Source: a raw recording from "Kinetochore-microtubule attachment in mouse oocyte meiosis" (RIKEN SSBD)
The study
The authors film live mouse oocytes and ask how the stability of kinetochore-microtubule attachments is regulated over time in meiosis I, looking at Aurora B/C kinase and PP2A-B56 phosphatase.

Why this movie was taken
It is one recording of a set for Figure S5E, made to compare oocytes expressing Nsl1 (a kinetochore protein), the phosphatase subunit B56ε, or B56ε fused to Nsl1, each tagged with mNeonGreen. The file name mentions only the two Nsl1 fusions; which one this oocyte had is not recorded. Left panel: confocal fluorescence, maximum projection of 17 planes 1.5 µm apart; green is the fusion, magenta is H2B-mCherry (chromosomes). Right panel: transmitted light, middle plane only, so it need not show the same depth. Field 30 µm (0.068 µm per pixel at source). 60 frames, about 15.1 min apart, 0 to 891.3 min; the stage at time 0 is not recorded, and no treatment time is given. Fast events fall between frames. Whole-field jumps are probably microscope re-centring. Smoothed, gamma 0.8, fixed contrast per channel, bleaching uncorrected; a weak channel may show mostly background.

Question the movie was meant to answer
In an oocyte expressing one of these fusions, how do the chromosomes and the green signal change in arrangement, position and brightness over time, and when?

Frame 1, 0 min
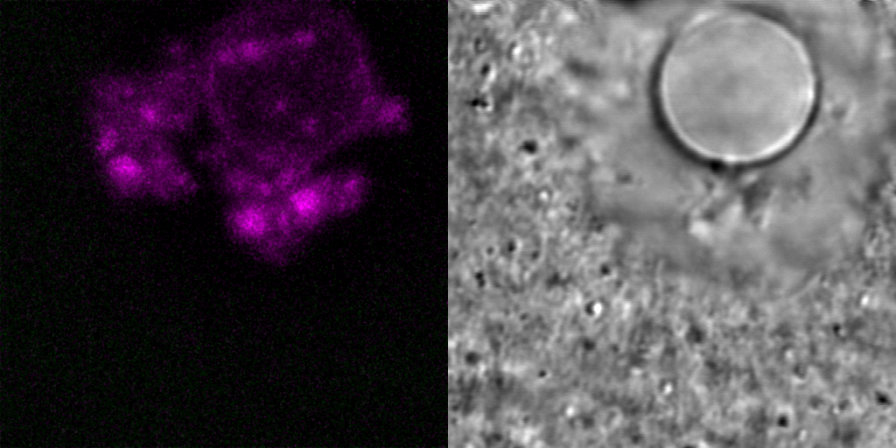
This is a fully grown mouse oocyte still held in prophase of meiosis I, before nuclear envelope breakdown. In transmitted light, a large smooth nucleolus about 10 µm across sits in a clear nucleoplasm that excludes the granular cytoplasm, so the germinal vesicle looks intact. H2B-mCherry shows uncondensed chromatin, with diffuse patches spread through the nucleus, some of it draped around the nucleolus as a faint shell. The brighter foci are probably chromocentres, where pericentromeric heterochromatin clusters. No individual bivalents can be made out.

When such oocytes resume meiosis, Cdk1 activity rises, the envelope breaks down, and 20 bivalents condense and are gathered by a spindle that forms without centrosomes. Kinetochores bind microtubules through outer components, including Nsl1, a subunit of the Mis12 complex. Aurora B/C phosphorylation destabilises these attachments, while PP2A-B56 opposes it, and stability normally increases over hours before anaphase I. Fusing B56ε to Nsl1 should bring phosphatase to kinetochores and so test whether early stabilisation harms alignment or segregation; Nsl1 alone would be the control.

The mNeonGreen channel is faint but not empty: the cytoplasm carries a weak diffuse signal and the germinal vesicle almost none. The fusion is probably present at a low level and kept out of the nucleus, although cytoplasmic autofluorescence could supply part of this contrast. No kinetochore foci can be seen.

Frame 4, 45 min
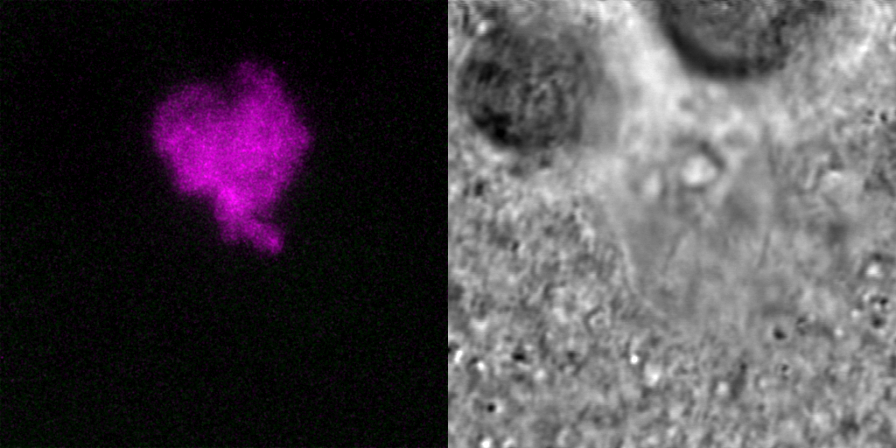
The oocyte has left prophase arrest and is undergoing nuclear envelope breakdown. The germinal vesicle was still smooth and intact at 15 min. By 30 min its outline was distorted, and the nucleolus had shrunk to about 7–8 µm and become rough. Now only a small vesicle-like remnant lies in an angular clear zone crossed by faint lines, probably folded envelope. Rising Cdk1 activity probably drives both the nucleolar disassembly and the envelope breakdown. Two dark rounded bodies beside the nuclear region exclude the cytoplasmic signal; they are probably vacuoles or droplets, not nuclear parts.

H2B-mCherry chromatin has drawn in from about 20 µm across to one brighter mass of 11–13 µm, still without resolvable bivalents. Condensation probably contributes, as does gathering of the chromosomes, in which actin and early microtubules may take part; neither is labelled here.

The mNeonGreen fusion entered the nuclear region between 15 and 30 min. It had been nearly absent there, then filled the whole region several times more brightly than the cytoplasm, and by 45 min only a weak excess around the chromatin remains. A pool already retained in the nucleus cannot explain this. Import, or leakage through a failing envelope followed by temporary binding, probably does, and the pool then disperses into the cytoplasm. Another oocyte of this set shows a similar brief filling just before breakdown. No kinetochore foci have formed.

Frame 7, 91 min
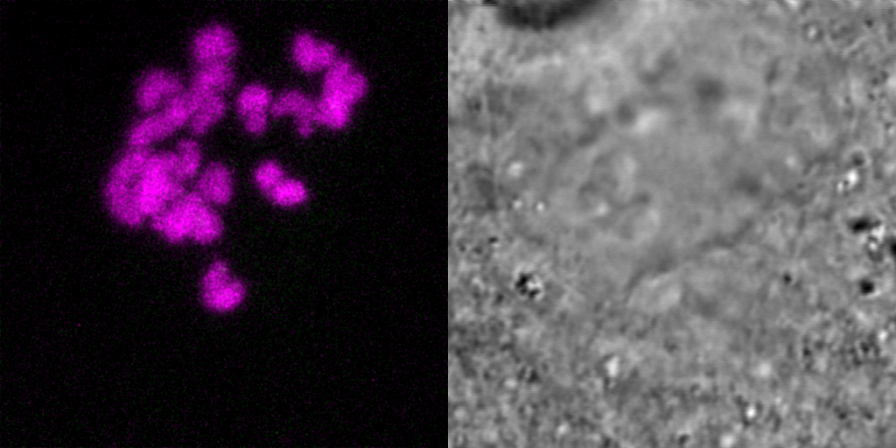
The oocyte has entered prometaphase I: its condensed chromosomes are resolving into separate bodies and spreading outward. The H2B-mCherry mass becomes lobed by 60 min, with one small body detached. That body, if it is the same one, lies farther out by 76 min. By 91 min the chromosomes span about 18–20 µm around a sparsely occupied centre, with several two-lobed bodies that are probably bivalents. In other mouse oocytes, microtubules first assemble into an apolar sphere and chromosomes move along its surface (PMC12457643), and this outward spread fits that. Without labelled microtubules, release of a chromosome cluster cannot be excluded.

The pale zone is still about 20 µm wide and partly outlined at 60 min. Its edge then blurs as envelope remnants disperse and cytoplasm mixes in.

The mNeonGreen fusion is beginning to load onto chromosomes as small foci. One or two are visible at 60–76 min, including one on the outlying body, and by 91 min a few more stand above the noise. They are probably kinetochores, but most are still too faint to place on individual bivalents, so the fusion's effect on attachments cannot be judged.

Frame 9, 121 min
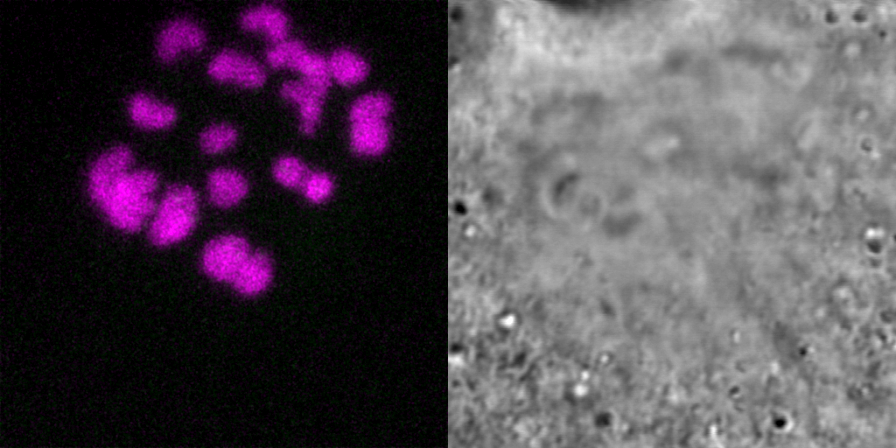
The oocyte remains in early prometaphase I, and its chromosomes are now individualising: the crowded group on one side of the chromosome array breaks up. By 106 min a body has apparently left that group and sits beside the outlying one; by 121 min another elongated body has separated. Most H2B-mCherry bodies are now discrete, and several are two-lobed, as expected of bivalents. The array still measures about 20 µm across, little more than at 91 min, so spacing inside it has become more even while overall expansion has slowed.

Microtubule-driven pushing, perhaps helped by motors on chromosome arms, probably separates them. A few bodies now lie within the projected centre; they could sit on the upper or lower surface of a microtubule ball, so this does not rule out a shell. No belt, plate or spindle axis has emerged, so there is no evidence of biorientation.

The mNeonGreen fusion now marks several well-separated chromosomes with small discrete foci, a little brighter than at 91 min. Kinetochore loading is therefore under way, though still weak, well before any bipolar axis appears.

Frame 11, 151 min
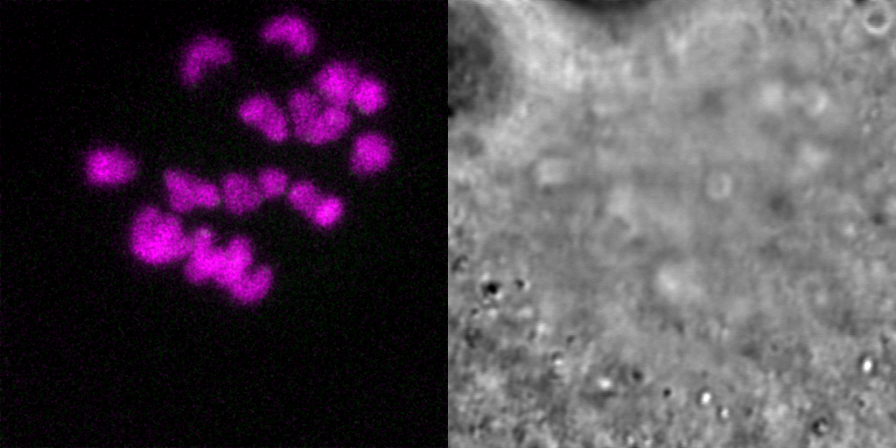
The oocyte remains in prometaphase I, and its bivalents are rearranging within an array that has stopped expanding, still about 20 µm across. By 136 min a body has split from the crowded group at one side. The remaining members then draw close to, or overlap in projection with, a neighbouring two-lobed body, so individualisation is still incomplete. Several inner bodies form an end-to-end row about 12 µm long by 151 min, but the others lie scattered on both sides. This could be chance overlap or the start of congression, and is not a metaphase plate.

Two peripheral bodies are now clearly crescent-shaped, with their ends curving toward the array's centre. Mouse centromeres lie near chromosome ends, so microtubules may be pulling kinetochores inward while the arms are pushed out. Arms simply wrapping around a microtubule ball would look similar.

The mNeonGreen fusion is now clearly localised in point-like foci across much of the chromosome array, brighter than at 121 min. Their small size, number and attachment to chromosomes fit kinetochores. The steady gain fits continuing expression or kinetochore assembly, which this movie cannot separate.

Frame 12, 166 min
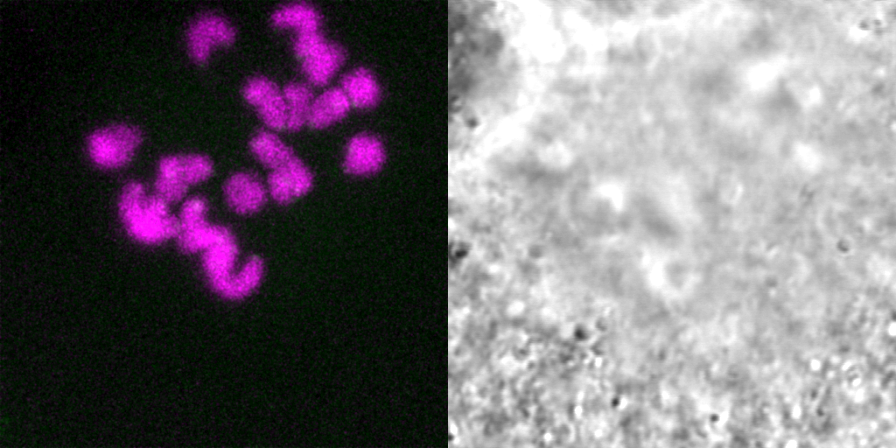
The bivalents are still being reshuffled in prometaphase I, with no net progress toward a plate. The inner row of 151 min has broken up: its members are now bent or tilted at different angles and have gaps between them, so it was a chance or transient alignment rather than the start of stable congression. The array keeps its roughly 20 µm spread, which suggests that local forces are moving chromosomes without an established bipolar axis to order them.

The crowded group on one side is opening into hooked and U-shaped bodies, with several free ends pointing toward the array's interior. This adds support for microtubules drawing centromeric ends inward while arms stay outside, though bending around a microtubule ball remains possible.

The mNeonGreen foci persist on most parts of the array and stand out a little more than at 151 min, several of them at chromosome ends, as expected of mouse kinetochores. The rise in diffuse signal coincides with a brighter transmitted image, so it need not reflect expression; the foci are measured against their own surroundings and do not depend on it.

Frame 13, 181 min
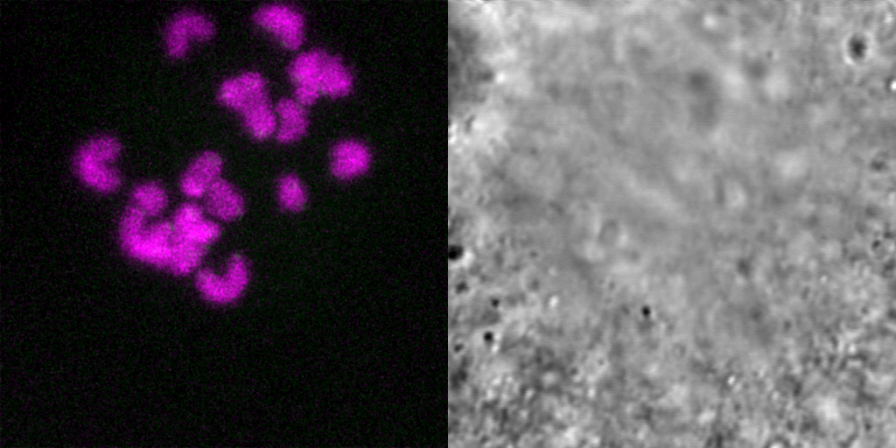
The oocyte is still in prometaphase I, and its bivalents are reorienting around an emptier interior instead of gathering into a plate. The inner bodies have parted into two loose groups on either side of a gap, with one small body left near its edge, while the whole array stays about 20 µm across.

At the rim, a body that looked rounded at 166 min is now C-shaped and opens inward. The U-shaped bivalent has separated from the crowded group with both ends facing the interior, although the rest of that group has drawn together again. Several rim bivalents now share this orientation, which favours inward pull on centromeric ends, but bending around a microtubule ball remains possible. Faint diagonal streaks in transmitted light near the gap could be spindle fibres; one plane cannot establish that.

The mNeonGreen foci keep their brightness although the diffuse signal has fallen back with the darker transmitted image. The 166 min haze was therefore probably optical, whereas the foci are a real and lasting kinetochore-like signal.

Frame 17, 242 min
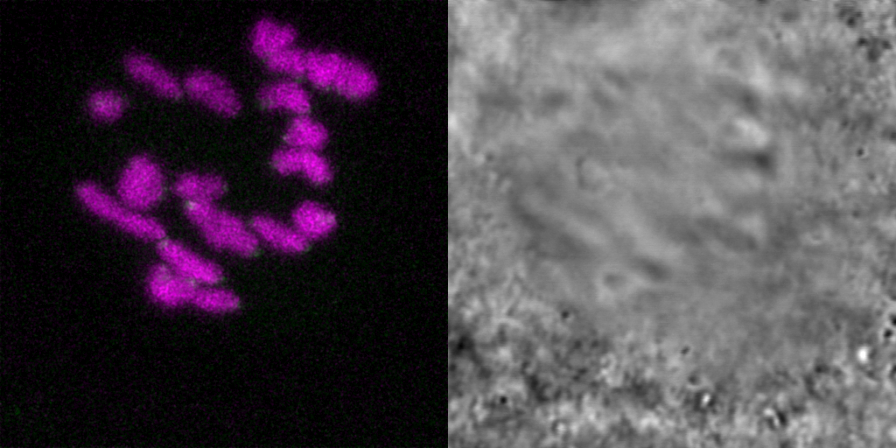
The oocyte has probably established a bipolar spindle axis, with many bivalents now stretched between opposing pulls. They first went on reshuffling: the interior gap of 181 min closed by 211 min, so it was transient, and some bivalents remained crescent-shaped until 227 min. By 242 min, most of the crescents have given way to straighter bodies, several 4–7 µm long and nearly parallel. Transmitted-light streaks share this axis, although some are probably the chromosomes themselves.

Sister kinetochores of each homologue pulled toward opposite poles from the other homologue would stretch a bivalent this way. In mouse oocytes the spherical spindle elongates through KIF11, and this stretches homologue pairs (PMC12457643). The mNeonGreen foci have kept brightening and now mark both ends of at least one stretched body, so this looks like a kinetochore signal rather than noise.

The bivalents still surround a sparse centre across about 20 µm. They may form an obliquely viewed prometaphase belt with a few nearer one pole; alignment is incomplete. Elongation alone cannot show whether attachments are stable or which fusion is present.

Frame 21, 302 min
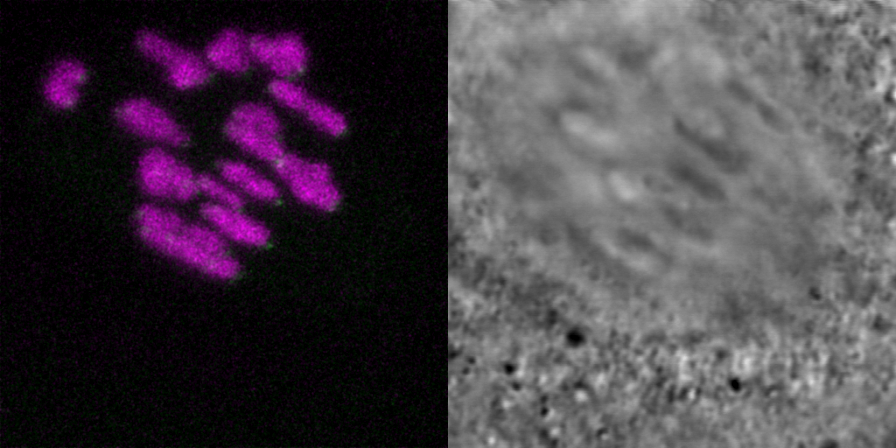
The oocyte is consolidating its bipolar spindle in prometaphase I and drawing bivalents into the array's interior. At 257 min one bivalent is still crescent-shaped, but from 272 min bodies occupy the formerly sparse centre, and by 287 min most elongated bivalents lie almost parallel. They keep this direction at 302 min, when transmitted-light streaks share it. Persistence across several frames supports biorientation, with opposing pulls stretching each bivalent, more strongly than 242 min alone did.

The group has become more compact, but its members remain staggered along the axis, so congression is incomplete. One body lies apart toward one pole and is not stretched. At 272–287 min its mNeonGreen signal sits mainly on the poleward side; at 302 min the body is notched, and its two foci, about 2 µm apart, face the group. If this is the same bivalent throughout, its kinetochores have turned from the near pole toward the spindle middle, as expected when wrong attachments are released and remade. Microtubules are not labelled, so its attachments remain inferred.

On the other bivalents the fusion marks the ends, repeatedly at both ends of the same stretched body, as homologous kinetochores should. The foci have stopped brightening steadily, and they cannot tell which fusion is present.

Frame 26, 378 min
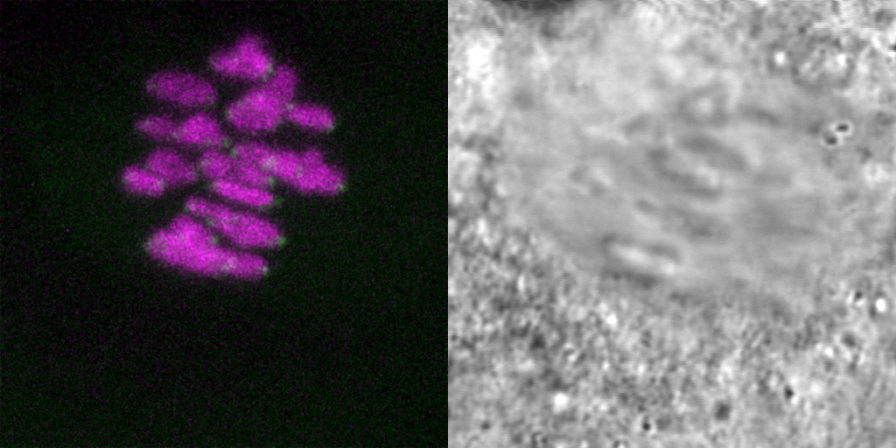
The oocyte continues congression on a bipolar spindle, and it can still recover misaligned bivalents. The body lying toward one pole at 302–317 min, with both mNeonGreen foci facing the group, is no longer separate by 332 min, when it has probably joined it. At 347 min a body stands apart toward the opposite pole, with its foci crowded on its poleward side, as if both homologues were drawn to that pole. At 363 min it lies stretched along the spindle axis with a focus at each end, the arrangement expected once the homologues are pulled to opposite poles, and by 378 min it is no longer separate. Whether both excursions involve the same bivalent cannot be told. Attachments that release and re-form, as Aurora B/C activity would allow, fit this sequence best; imbalanced pulling or motor transport could also contribute.

The other bivalents stay nearly parallel while their shared axis turns, by spindle or whole-oocyte rotation. The group still spans about 15 µm along the axis, so this is not yet a tight metaphase plate, and no homologues have visibly separated.

The fusion marks most bivalent ends, and a fainter signal now spreads along the chromosome bodies while H2B-mCherry barely changes. Some fusion may be accumulating on chromatin, although scattered light from the foci could add to it. The diffuse cytoplasmic rise at 378 min coincides with a brighter transmitted image and may be optical.

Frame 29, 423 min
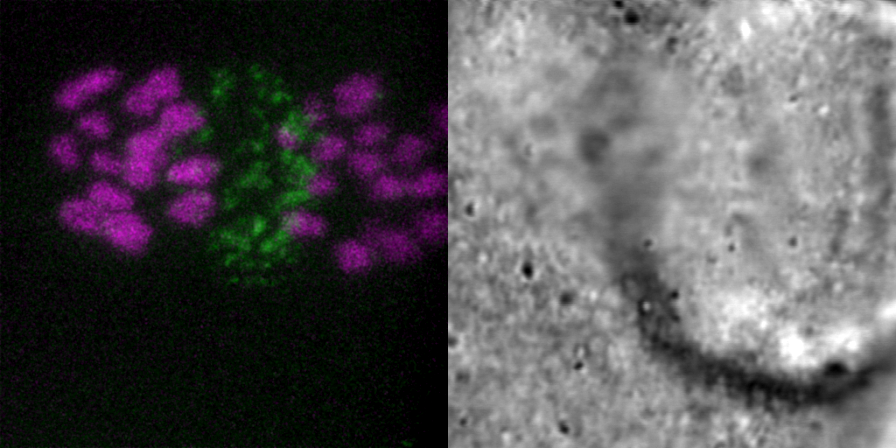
The oocyte has passed through anaphase I and is extruding its first polar body. At 393 min elongated bivalents still carried mNeonGreen foci at their ends. At 408 min the bodies look shorter and form a ring with others inside it, but the foci are still there in similar number, so these are probably intact bivalents seen more nearly end-on as the spindle tilted. Fifteen minutes later H2B-mCherry chromosomes form two groups across a largely chromosome-free gap, which places anaphase onset most likely between 408 and 423 min; the anaphase-promoting complex has probably triggered separase to release arm cohesion. In transmitted light, a curved cortex bounds a rounded lobe around one group, probably the polar body; furrow closure is not resolved.

The mNeonGreen fusion now fills the gap as a patchy, brighter band about 7 by 14 µm, while foci on the separating chromosomes are fewer and weaker than at 393 min. Recruitment to the central spindle is the likely reason. Two other oocytes of this set form a similar band between separating chromosomes and a third does not, so it is a reproducible product of some of these fusions rather than a chance patch of autofluorescent organelles. It does not identify the fusion.

No tight metaphase plate was captured, and both groups remain loosely spread. One extends beyond the field, so equal segregation cannot be checked.

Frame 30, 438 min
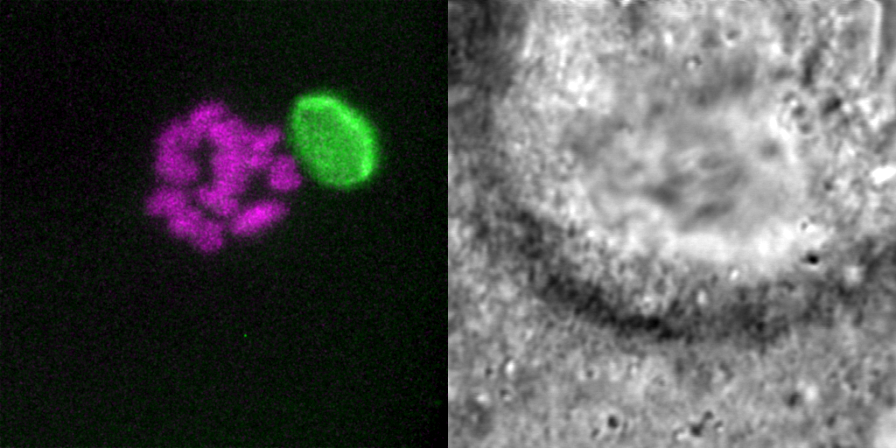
The oocyte is in telophase I, and its cleavage furrow has probably squeezed the central spindle into a midbody. The patchy mNeonGreen band, about 7 by 14 µm at 423 min, is replaced beside the chromosomes by a sharply bounded, much brighter oval of about 5–6 by 7 µm with a bright rim. A midbody disc or ring seen obliquely would look like this. Its summed signal is nearly twice that of the band, so compaction alone may not be enough and more fusion has probably been added, though a projection cannot give exact amounts. Other oocytes of this set make the same change from band to compact body. Mouse oocyte midbodies hold ribonucleoproteins and actively translate (PMC10654508), so local synthesis is one possible reason for the accumulation; binding to a midbody protein is another.

On the chromosomes, kinetochore foci can no longer be told from noise. The fusion has probably left the kinetochores as Cdk1 activity falls, or become too weak there to detect.

The visible H2B-mCherry group has tightened into a rosette about 10 µm across with small gaps inside. Its chromosomes remain condensed, as expected because mouse oocytes normally go to metaphase II without re-forming a nucleus. The second group is absent; a tilted division axis or re-centring may have put it outside the imaged volume. I therefore cannot tell whether the oocyte or the polar body holds this set, or confirm abscission or equal segregation.

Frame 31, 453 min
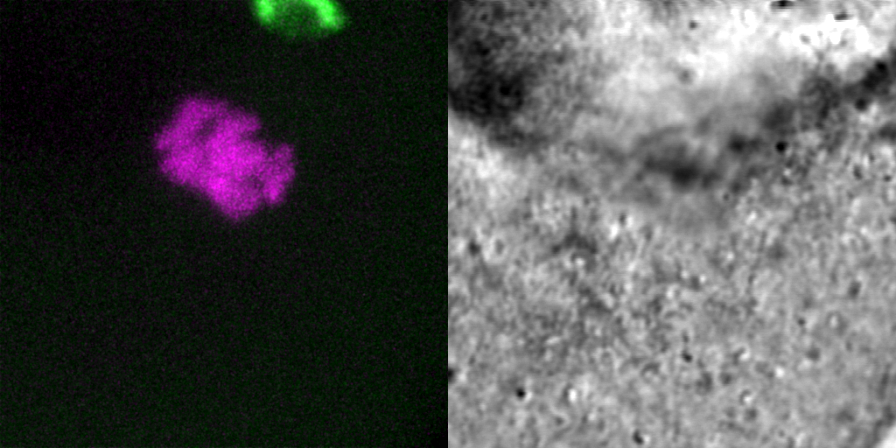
The oocyte is in late telophase I or just beyond, and the visible chromosomes probably belong to the oocyte rather than the polar body. In transmitted light they now lie at the margin of a broad expanse of granular cytoplasm, just beneath what looks like the cortex, although that single plane may be at another depth.

The open H2B-mCherry rosette has become a denser mass about 9–10 by 6 µm, its flat side roughly facing the mNeonGreen structure. The chromosomes may be clustering as the anaphase spindle disassembles, but a flat rosette turned more edge-on would look similar. They stay condensed, with no sign of a nucleus re-forming.

The mNeonGreen structure, still about 6 µm across, now lies about 4 µm from the chromosomes and beyond the apparent cortex, where a midbody connecting to the polar body would be. Its bright sides and dim centre fit a ring or shell, supporting the midbody reading. The field edge cuts it off, so neither its total brightness nor abscission can be judged.

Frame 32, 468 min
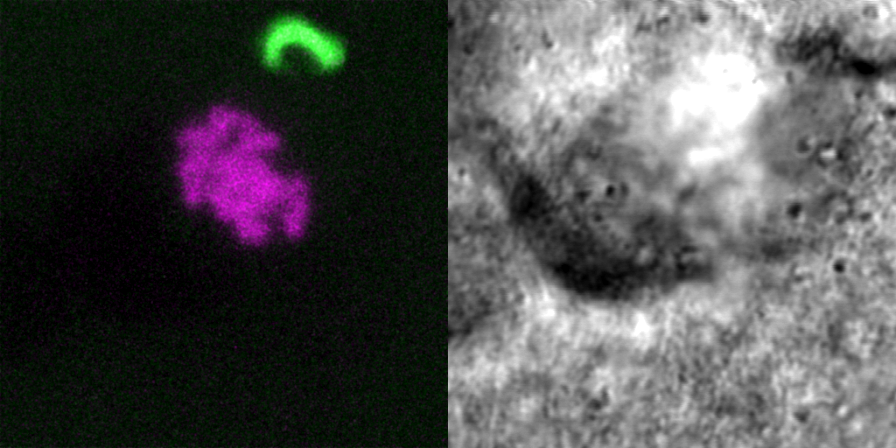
The oocyte is still resolving its first division, and its midbody candidate has taken on a clearer form. Now wholly in view, the mNeonGreen structure is a smooth arch about 6 by 4 µm, open toward the chromosomes. The dim side seen at 453 min therefore now looks like a real gap or weak rim. Its bulge points away from these chromosomes. In other mouse oocytes the early telophase midbody carries a cap that bulges toward the polar body (PMC10654508); if this is such a cap, the visible set belongs to the oocyte. The movie has no midbody marker, so this is a guess, and an aggregate bent around something unlabelled could look similar. Its persistence shows that the fusion stays concentrated there; abscission remains unresolved.

The H2B-mCherry chromosomes remain condensed in much the same mass, 3–4 µm from the arch, with slightly clearer lobes at the edge and still no detectable kinetochore foci. No nucleus is re-forming, which fits progress toward meiosis II, though polar-body chromosomes can look similar.

A dark curved boundary in transmitted light now lies around or over the chromosomes. It resembles the rim of the dark rounded bodies seen beside the nucleus early in the movie more than a polar-body outline, so it does not weaken the 453 min assignment of this set to the oocyte.

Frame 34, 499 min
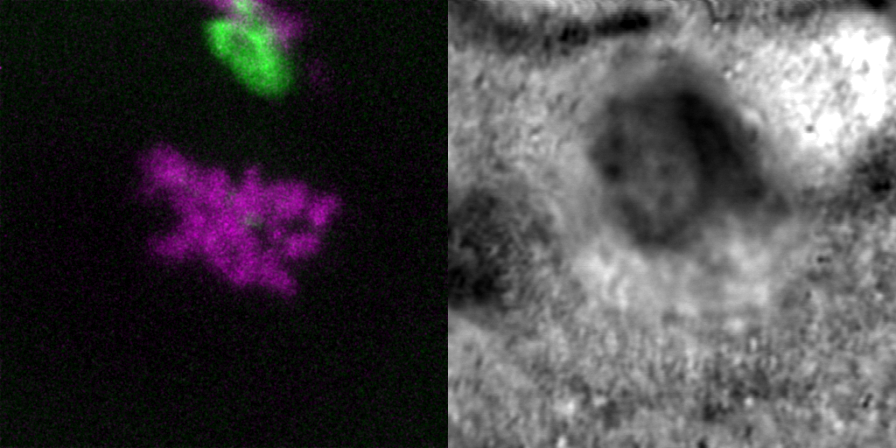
The oocyte has probably begun assembling its second meiotic spindle, because the visible chromosomes are spreading again without having re-formed a nucleus. By 483 min the dense H2B-mCherry mass opened into discrete bodies with gaps, about 10 by 11 µm; by 499 min it is an irregular group about 13 by 10 µm with projecting arms. A rosette turned face-on could explain the first step, but the later size exceeds the 10 µm rosette of 438 min, so real dispersal, probably by new microtubules, is likely. This favours the oocyte as the owner of this set, although polar-body chromosomes can also spread. The dark rounded body that overlaps them in transmitted light is a separate structure, like those present before anaphase.

A few mNeonGreen foci have returned to these chromosomes, first at 483 min, after none could be detected at 453–468 min. Kinetochores are probably reloading the fusion for meiosis II, although only a handful are bright enough to see.

A second H2B-mCherry group, probably the sister set, reappears beyond the mNeonGreen structure, partly overlapping it in projection by 499 min. That position, and the structure's change from an open arch to a hollow oval about 7 by 4–5 µm, supports a midbody ring changing orientation, though an aggregate could still look similar. Abscission remains unresolved.

